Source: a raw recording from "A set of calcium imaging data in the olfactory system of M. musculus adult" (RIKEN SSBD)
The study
The authors use in vivo two-photon GCaMP imaging of sensory neurons, their axon terminals in olfactory bulb glomeruli, and mitral/tufted (M/T) cells, comparing activity during nasal airflow and during odors at several dilutions.

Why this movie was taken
It is one trial of a concentration series with amyl acetate and ethyl hexanoate (each at 1:300 and 1:900 among the trials listed) and a no-odor blank. Here the odor is ethyl hexanoate 1:900 (inferred from the file label). The mouse is tracheotomized, with artificial sniffing, one cycle per 0.6 s (inferred). M/T cells, probably their dendrites in glomeruli (inferred), carry GCaMP3, brighter when calcium rises. Both panels show the same 445 x 24 µm strip (0.66 µm per pixel, enlarged 3x). Top: fluorescence, fixed contrast. Bottom: dF/F against the mean of 48-53 s; black no change, red +30%, yellow +80%, white +150% or more, blue -25%, cyan -50%. 206 frames, 0.107 s apart, each the mean of 3 scans, cover 48.0-69.9 s of a 73 s recording. Stimulus times are not recorded; odor onset near 55 s is inferred from other trials' signal timing, and its end is unknown. The dF/F is blurred (4 µm) and detector offset is not subtracted. Motion and bleaching are uncorrected, so drift can mimic signal. No structure is labelled.

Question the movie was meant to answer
Does M/T cell calcium change during this odor at this dilution, and if so where in the strip, when, in which direction, and with any relation to the sniff cycle?

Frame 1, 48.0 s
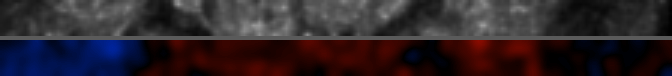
The strip probably crosses several olfactory bulb glomeruli, where mitral/tufted (M/T) cells spread their dendritic tufts to receive input from sensory axons. In the mouse, each glomerulus collects axons from neurons expressing one receptor type. M/T output reflects that excitation, shaped by inhibition from periglomerular and granule cells, so an odor can raise or lower calcium. Nasal airflow alone can also drive M/T cells, partly because sensory neurons respond to mechanical stimulation, and different glomeruli can follow the sniff at different phases. The experiment asks what dilute ethyl hexanoate adds to this rhythm.

GCaMP3 fills finely textured patches, roughly 60-100 µm across and separated by dim gaps, as expected for dendritic tufts in neighboring glomeruli. About 7 s before the inferred odor onset, M/T cells are not at a uniform rest. Calcium in the patch at one end is modestly below its own 48-53 s mean, with the change stopping near the dim gap, while the central patches and the one beyond them sit slightly above theirs. This patch-wise split suggests that each glomerulus's dendrites share ongoing activity, perhaps at different sniff phases. A single frame cannot establish a rhythm, and slow drift or noise could contribute.

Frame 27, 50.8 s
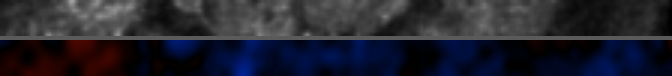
M/T dendrites follow the 0.6 s airflow cycle before any odor is expected, so the split seen at 48.0 s is sniff-locked activity rather than slow drift. The end patch and the first central patch each swing about 5-6% around their means, once every sniff. The end patch peaks about 0.2 s after the central patches, more than a third of a cycle, which makes the two look opposed at many moments: at 50.8 s the end patch is above its mean while both central patches are below theirs.

In other rodents, airflow alone drives sensory axons in about half of glomeruli and mitral cells in more, by amounts that seem to depend on the receptor (PMC13116878). Here receptors feeding the end patch probably respond later in the airflow, or local inhibition delays its M/T cells. The dim far end keeps the central patches' timing, so it may partly carry out-of-focus light from dendrites. Tissue motion is an unlikely source, because the strip hardly moves and does not move with the sniff.

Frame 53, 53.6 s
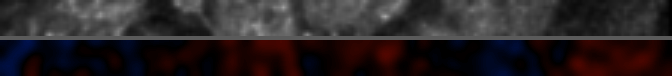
M/T dendrites keep cycling around their pre-odor means with no sustained rise or fall, so airflow-linked activity still dominates. Through this interval the end patch peaks every 0.6 s, at 51.3, 51.9, 52.5 and 53.0 s, each time about 0.2 s after the central patches. Neither the size of the swings, about 6% in the end and first central patches, nor the delay between them has changed since 50.8 s, as expected if a steady artificial sniff drives each glomerulus at its own phase.

The patch beyond the central ones pulses only weakly, by 1-2%, so its own sniff phase is hardly measurable; its M/T cells probably receive little airflow drive. The dim far end swings by about 4% with nearly the central patches' timing, which could be dendrites there or light from neighboring tissue.

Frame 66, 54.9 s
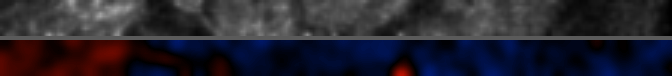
M/T dendrites are still following airflow up to the inferred odor onset, with no response yet outlasting one sniff. The end patch peaks at 53.6-53.7, 54.3 and 54.8-54.9 s and the central patches peak about 0.2 s before it each time, the same order and size as before. The last end-patch rise, about 7-8%, arrives when the next airflow pulse is due and is no larger than earlier ones, so it is routine airflow activity rather than the first odor-bearing sniff. Most of the strip is below its mean at 54.9 s because the other glomeruli are then in their sniff trough.

The second central patch leads the first by roughly 0.05 s, which is why the two can briefly differ, as at 54.5 s. Receptor timing or local inhibition could set this small lead.

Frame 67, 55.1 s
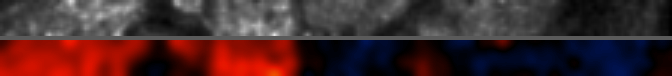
M/T dendrites in the end patch and the first central patch now rise together, the first clear response, probably to ethyl hexanoate. The end patch goes from its usual airflow peak of about 7% to about 23% above its mean. The first central patch goes from slightly below its mean to a similar level within 0.1 s, a sixth of a sniff, and brightens in raw fluorescence too. Before odor these two patches peaked about 0.2 s apart in each sniff, so a larger, shared rise is not just the usual airflow rhythm.

The rise stops sharply at the dim gap before the second central patch, which stays near or below its mean, as does most of the strip beyond. Such selectivity suggests that receptors feeding some glomeruli bind the odor, with sensory axons releasing glutamate onto M/T tufts and calcium entering the dendrites. As the end patch was only at its ordinary airflow peak a moment ago, nothing shows that its odor input arrives earlier than its neighbor's. Whether the response persists across sniffs is not yet known.

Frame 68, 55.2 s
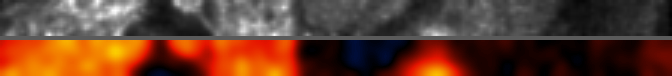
M/T dendrites in the end patch keep gaining calcium, which strengthens the case for an odor response. In 0.1 s their signal climbs from about 23% to 50-55% above the pre-odor mean, well beyond the earlier airflow swings. The first central patch gains less, reaching about 43%. GCaMP3 responds slowly, so the underlying spiking and calcium entry were probably faster than this climb. The dark gap between the two patches and the second central patch stay near or slightly below baseline, which argues against a general brightness change and suggests glomerulus-specific receptor input.

A third site now brightens between the second central patch and the one beyond. It goes from about 7% to 65% at its core in 0.1 s, strongest at the strip's edge, in raw fluorescence too. The strip does not shift measurably as this happens, so it is probably the margin of another activated glomerulus lying mostly outside the strip rather than a bright structure moving into view. The patches beyond only return to about baseline.

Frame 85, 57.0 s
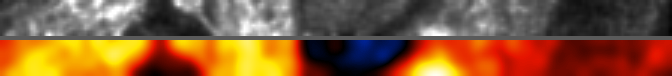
M/T dendrites in the two early-responding patches hold their calcium rise across about three sniffs, so this is a sustained odor response. The end patch peaks near 85% at 55.8 s and again at 56.4 and 57.0 s, dipping to 50-60% between, as expected from input renewed with each sniff. These peaks come about 0.24 s earlier in the airflow cycle than before odor, so the odor probably changes when in the sniff these cells are driven, as well as how strongly. The first central patch climbs to about 80% and stays there with little ripple, perhaps through more continuous input or firing. The edge site persists too and pulses nearly in step with the end patch, with too little tissue movement to explain it.

The second central patch loses its airflow pulses: swings of about 5% flatten to about 1%, held some 3% below its mean, although they continue at full size in a no-odor trial. Odor-linked inhibition of its M/T cells or loss of their receptor drive is likely.

The patch beyond responds late: near baseline until 56.1 s, about 15% up at 56.5 s and 33% at 57.0 s. Weaker receptor input that builds over sniffs, or slow release from inhibition, could explain this delay. The dim far end also begins pulsing to 15-20%, but it does the same at this time in the no-odor trial, so a flow or carrier change probably drives it rather than ethyl hexanoate.

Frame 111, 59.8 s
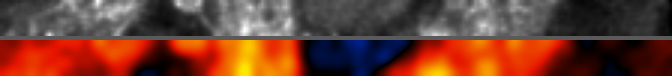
M/T dendrites in the three responding glomeruli stay calcium-raised almost 5 s after the inferred onset, but with different time courses. The end patch is still driven once per 0.6 s sniff, and the response slowly runs down: its peaks fall from about 70% at 57.0 s to 58% at 59.5 s, and its troughs from nearly 50% to 30%. The first central patch ripples little and eases from about 76% to 54%. Receptor adaptation or growing inhibition could explain both declines. The late patch climbs from about 33% to 60% by 58.2 s, holds near 50-55% for about a second, then slips to 40-45%. The second central patch stays flat and slightly suppressed, with its airflow pulses still missing; persistent lateral inhibition is possible, although strong lateral inhibition of M/T cells was scarce when mapped in mice (PMC6367436).

The edge site swings between roughly 65% and 125-140%, nearly in step with the end patch, while the neighboring patch texture stays within about 0.3 µm of its place. M/T activity is therefore a better explanation than tissue motion. The dim far end keeps pulsing by a similar amount in a no-odor trial, so its rhythm does not report ethyl hexanoate.

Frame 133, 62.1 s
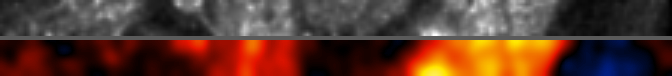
M/T dendrites switch out of the odor-driven state between about 61.4 and 62.1 s, each glomerulus in its own way, probably because ethyl hexanoate ends. The far end's pulsing, which also accompanies a no-odor stimulus, stops at about 61.4-61.5 s in both trials, which fits the delivery line switching off. The end patch still peaks at 56% at 61.25 s, then falls to 18% by 61.7 s, pauses there instead of pulsing again, and is at 7% by 62.1 s.

The two central patches do the reverse. The first had sunk to about 30% at 61.5 s, then jumps back to about 52% at 61.8-61.9 s before dropping to 27%. The second, flat and slightly suppressed until 61.6 s, rises to about 11% at the same moment and returns near baseline. Both probably regain airflow-driven bouts as odor drive or inhibition lifts, and the first patch's return argues against passive calcium clearance. The reappearance in the second supports odor-linked suppression over drift.

Meanwhile, the late patch climbs from about 35% to 58%, perhaps an off-response or release from inhibition. The edge site stays high, at roughly 65-100%, but its last peak comes later in the sniff than the peaks during odor. The far end dips slightly below baseline, as it does without odor.

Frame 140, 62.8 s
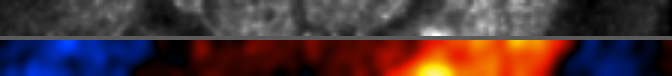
M/T dendrites in the end patch now lose calcium to below their pre-odor level, an undershoot after the odor response. They are at about 7% at 62.1 s, cross baseline by 62.3 s and are about 13% down at 62.8 s, with no pulse over about one sniff. Because the baseline includes airflow-driven activity, lingering inhibition or adapted receptor neurons could have silenced part of that drive. Bleaching is less likely, since the fall is fast and confined to this patch.

Both central patches meanwhile give one airflow-like bout, peaking at 62.4 s and back at about 10% by 62.8 s. The first rises from about 24% to 35%. The second reaches about 21%, roughly three times its pre-odor peaks, so its cells rebound beyond recovery after their suppression. Strong drive onto cells just released from inhibition could explain that.

The late patch eases from about 58% to 45%. Its M/T cells probably still receive excitation or remain disinhibited, outlasting the early responders. The edge site stays high, and the far end remains modestly low, as it does after a no-odor stimulus.

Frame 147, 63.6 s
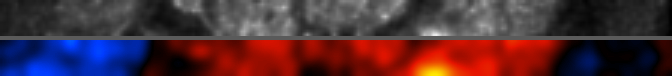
M/T dendrites in the two central patches keep a shared, airflow-like rhythm while the end patch stays suppressed. Both central patches rise to roughly 15-20% above baseline at 63.0-63.1 s, sink to near baseline at 63.4-63.5 s and rise again at 63.6 s, in step with the 0.6 s sniff. The edge site swells at 62.8 and 63.4 s, when they are low, to about 110-120% at its core. Before odor it rose and fell with the second central patch, so it has changed sniff phase, which rhythmic tissue motion would not do; M/T activity there is likely.

The end patch shows almost no ripple and settles from about 13% to 17% below its mean. Airflow clearly still reaches other glomeruli, so its loss of drive is local, probably through adapted receptor neurons or persistent inhibition of its M/T cells.

The late patch declines steadily from about 45% to 23%, with little pulsing, as its prolonged excitation or disinhibition probably fades. The far end stays slightly low.

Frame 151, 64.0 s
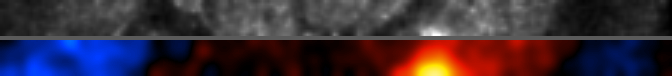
M/T dendrites in the two central patches finish another airflow-like pulse. From about 15-22% above baseline at 63.6-63.7 s, they fade together to near baseline by 63.9-64.0 s, roughly one sniff after their previous trough. Both patches dim throughout in raw fluorescence while their borders barely move, so a real calcium fall is more likely than tissue motion. Firing probably pauses between bouts of airflow-driven input, and GCaMP3's slow decay may hide a sharper stop.

The end patch does not join in. It stays nearly 20% down through this cycle, which supports a lasting local loss of airflow drive, through adapted receptors or inhibition.

The edge site swells from about 75% to 110-115% as the central patches fall, keeping the opposite phase. With no measurable movement of the strip, M/T activity at a different sniff phase is the better explanation. The late patch eases only slightly, from about 23% to 16%, and the far end stays slightly low.

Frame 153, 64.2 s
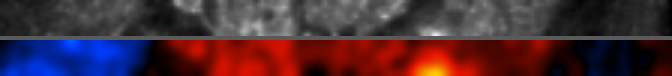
M/T dendrites in the two central patches begin another airflow-like pulse, on time for the 0.6 s sniff: they rose at 63.6 s and rise again by 64.2 s. The first central patch climbs from near baseline to about 23% up, most of it in the last 0.1 s, and brightens in raw fluorescence. The second rises less, to about 16%. They nearly share a sniff phase, with receptor input or local inhibition setting different pulse sizes.

The edge site falls from about 110-115% to 70-75% meanwhile, so its opposite phase repeats. Its raw spot dims in place, which fits M/T activity at another phase.

The end patch stays nearly 20% down with no pulse, so its local loss of drive persists. The late patch eases to roughly 12% as its prolonged response fades, and the far end drifts back toward baseline.

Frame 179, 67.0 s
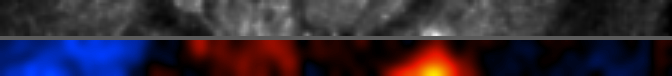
M/T dendrites in the first central patch pulse once per 0.6 s sniff, and the pulses grow. Successive peaks reach about 26% at 64.3 s, 31% at 64.9 s, 33% at 65.5 s and 35% at 66.1 and 66.7 s, with troughs near 7-12% between. These swings are about twice the pre-odor ones, and no such increase follows a no-odor stimulus, so airflow drive to this glomerulus is probably enhanced after odor, through stronger receptor input or waning inhibition.

The second central patch pulses to only about 8-14% and peaks slightly before the first, so the two share a rhythm but not identical timing.

The edge site keeps the opposite phase but weakens, from about 105% at 65.2 s to 75% at 67.0 s, three cycles later. Activity is probably fading there. The late patch gives one last bump to 18% at 64.8 s and is at baseline by about 66 s, ending its prolonged response, while the end patch stays 15-20% down.

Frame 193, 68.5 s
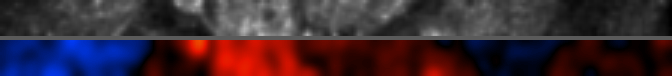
M/T dendrites in the first central patch now follow airflow at a steady size. They climb from about 12% above baseline at 67.0 s to nearly 30% at 67.3 s, fall below 10% by 67.7 s, reach 29% at 67.9 s, then dip at 68.2 s and return to 25% at 68.5 s. This fits the 0.6 s sniff, with the patch borders barely moving. The growth seen up to 66.7 s does not continue, so airflow drive there has probably levelled off or begun to ease.

The second central patch follows more weakly, up to about 10%. The far end also ripples in step, by only a few percent, as it does without odor.

The edge site stays out of phase, and its highs decline slowly, from about 75% at 67.0 s to 70% at 67.5 s and 65% at 68.2 s, its raw spot dimming in place. M/T excitation is probably fading there over many sniffs.

The end patch, still about 15-18% down with little ripple, shows no recovery. The late patch stays at baseline.

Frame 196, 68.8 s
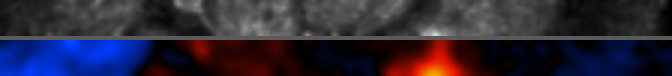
M/T dendrites in the two central patches end another airflow-driven bout, and the edge site begins its own. The first central patch falls from about 25% above baseline to 6% within 0.3 s, half a sniff, with most of the loss by 68.7 s. The second fades with it, from about 7% to baseline. Firing probably pauses between airflow-driven inputs while calcium is cleared.

The edge site climbs from about 25% to 60%, keeping the opposite phase. Its raw spot brightens in place while the neighboring patch borders barely move, which favors M/T activity at another sniff phase. This high is only slightly below the previous one, so its excitation is fading slowly.

The far end dips slightly with the central patches, weakly enough to be background. The end patch stays about 15-18% down without a clear pulse, and the late patch remains near baseline.

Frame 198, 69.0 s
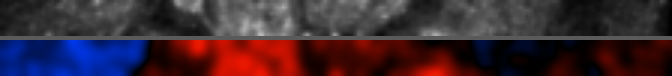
M/T dendrites in the two central patches receive their next airflow-driven input on schedule, about half a sniff after the previous bout ended. The first central patch climbs from about 6% above its pre-odor mean to 12% at 68.9 s and 25% at 69.0 s, with most of the gain in the last 0.1 s. Its texture brightens in place in raw fluorescence, so calcium entry explains this better than tissue motion. The second goes from baseline to only about 9%, mostly by 68.9 s, so it shares the rhythm but probably gets weaker drive or stronger inhibition.

The edge site does the reverse, falling from about 60% to 30% as its raw spot dims in place. This repeats its opposite phase. The far end turns slightly positive, too weakly to separate from background.

The end patch stays about 15-18% down with at most a faint ripple, and the late patch remains near baseline, so neither visibly joins this cycle.

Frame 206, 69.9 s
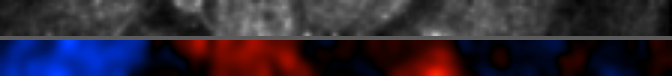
M/T dendrites in the two central patches complete one more full airflow cycle, sampled closely enough to show that their timing differs. The second patch is highest at 69.0 and 69.6-69.7 s, at about 10%. The first peaks at about 25% at 69.0-69.1 s and 27% at 69.7 s, after dropping to 7% at 69.5 s. Folded over several sniffs, the second leads by only about 0.06 s, less than one time point, and it did so before odor too. Earlier receptor input, or inhibition that cuts the second patch's bout short, could explain this small, lasting lead.

The edge site keeps the opposite phase, reaching about 50% at 69.4-69.5 s and falling to about 20% at 69.7 s. Its raw spot changes in place, which favors M/T activity.

The end patch stays about 15-18% down with only a faint ripple, some 8 s after its odor response collapsed. Its fine texture is still recognizable, and the same undershoot follows the 1:300 trial but not a no-odor or amyl acetate trial, so lasting adaptation or inhibition is much likelier than a focus change. The late patch stays near or just below baseline.

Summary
Mitral/tufted (M/T) dendrites share sensory input within a glomerulus, while local inhibition shapes their output, so neighboring patches can respond independently. Before odor (48-54.9 s), calcium followed the 0.6 s airflow cycle by about 5-6%, with the end patch peaking some 0.2 s after the central patches. From 55.05 s, the end and first central patches gained calcium together, reaching about 85% above baseline and staying raised for some six seconds. The end patch kept pulsing, about 0.24 s earlier in the sniff than before. The edge site also brightened, the second central patch lost its airflow pulses, and the patch beyond rose only from about 56.3 s. At about 61.4-62.1 s the end patch collapsed, the late patch climbed to about 58% before returning to baseline by 66 s, and both central patches regained airflow pulses larger than before odor. The edge site pulsed in opposite phase, slowly fading. The end patch stayed 15-20% below its pre-odor mean, nearly without ripple, through 69.9 s. Receptor selectivity, adaptation and inhibition probably explain these differences.

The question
Yes, with limits. M/T calcium changes with ethyl hexanoate 1:900. Two patches rise at 55.1 s (see 55.1 and 55.2 s) and stay high until about 61.4 s; the edge site joins at 55.2 s. A third patch rises late and outlasts the first two (57.0, 62.8 s). The second central patch is held about 3-5% below its mean without airflow pulses, then rebounds (62.8 s). The end patch undershoots from about 62.4 s (62.8, 67.0 and 69.9 s). In the no-odor trial none of these patch changes appears, and airflow pulses continue throughout; only the edge site rises slightly, by about 10%. The far end is the exception: it rises equally without odor, so it does not report ethyl hexanoate. Sniff relation is clear at full sampling, at 0.60 s in every epoch, and odor shifts the phase of the end patch and later of the edge site. The strip hardly moves. The 1:300 trial shows the same pattern and similar early-patch peaks, with a larger late-patch response, so dose dependence here is weak. Each condition is one trial, and stimulus and sniff times are unrecorded.

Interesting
1. The end patch loses its airflow ripple after odor and settles well below its pre-odor dips (17% against 8% at most). The same happens at 1:300, but not after amyl acetate or no odor, and its texture persists, so focus drift is unlikely. Fairly sure that ethyl hexanoate silenced its airflow drive. Habituation after long odor exposure reflected reduced peripheral input in other mice (PMC4585128). Image sensory axon terminals there: dim terminals would favor receptor adaptation or presynaptic inhibition, normal ones inhibition of M/T cells.

2. The second central patch loses its airflow pulses during odor and rebounds to about three times their size just after 62 s, while the late patch strengthens as the end patch collapses. Release from lateral inhibition could explain both. The timing is clear, the mechanism uncertain, since strong lateral inhibition was scarce when mapped in mice (PMC6367436). Vary odor duration, then block GABA receptors locally.

3. Odor changes sniff phase. The end patch's pulses come about 0.24 s earlier during odor, and the edge site, in step with the second central patch before odor, pulses about 0.3 s out of step afterward; both recur at 1:300. Motion would not change phase this way. Moderately sure for the end patch, less so for the edge site, which lies at the strip's edge. Image a larger field with recorded airflow, then vary the sniff rate.

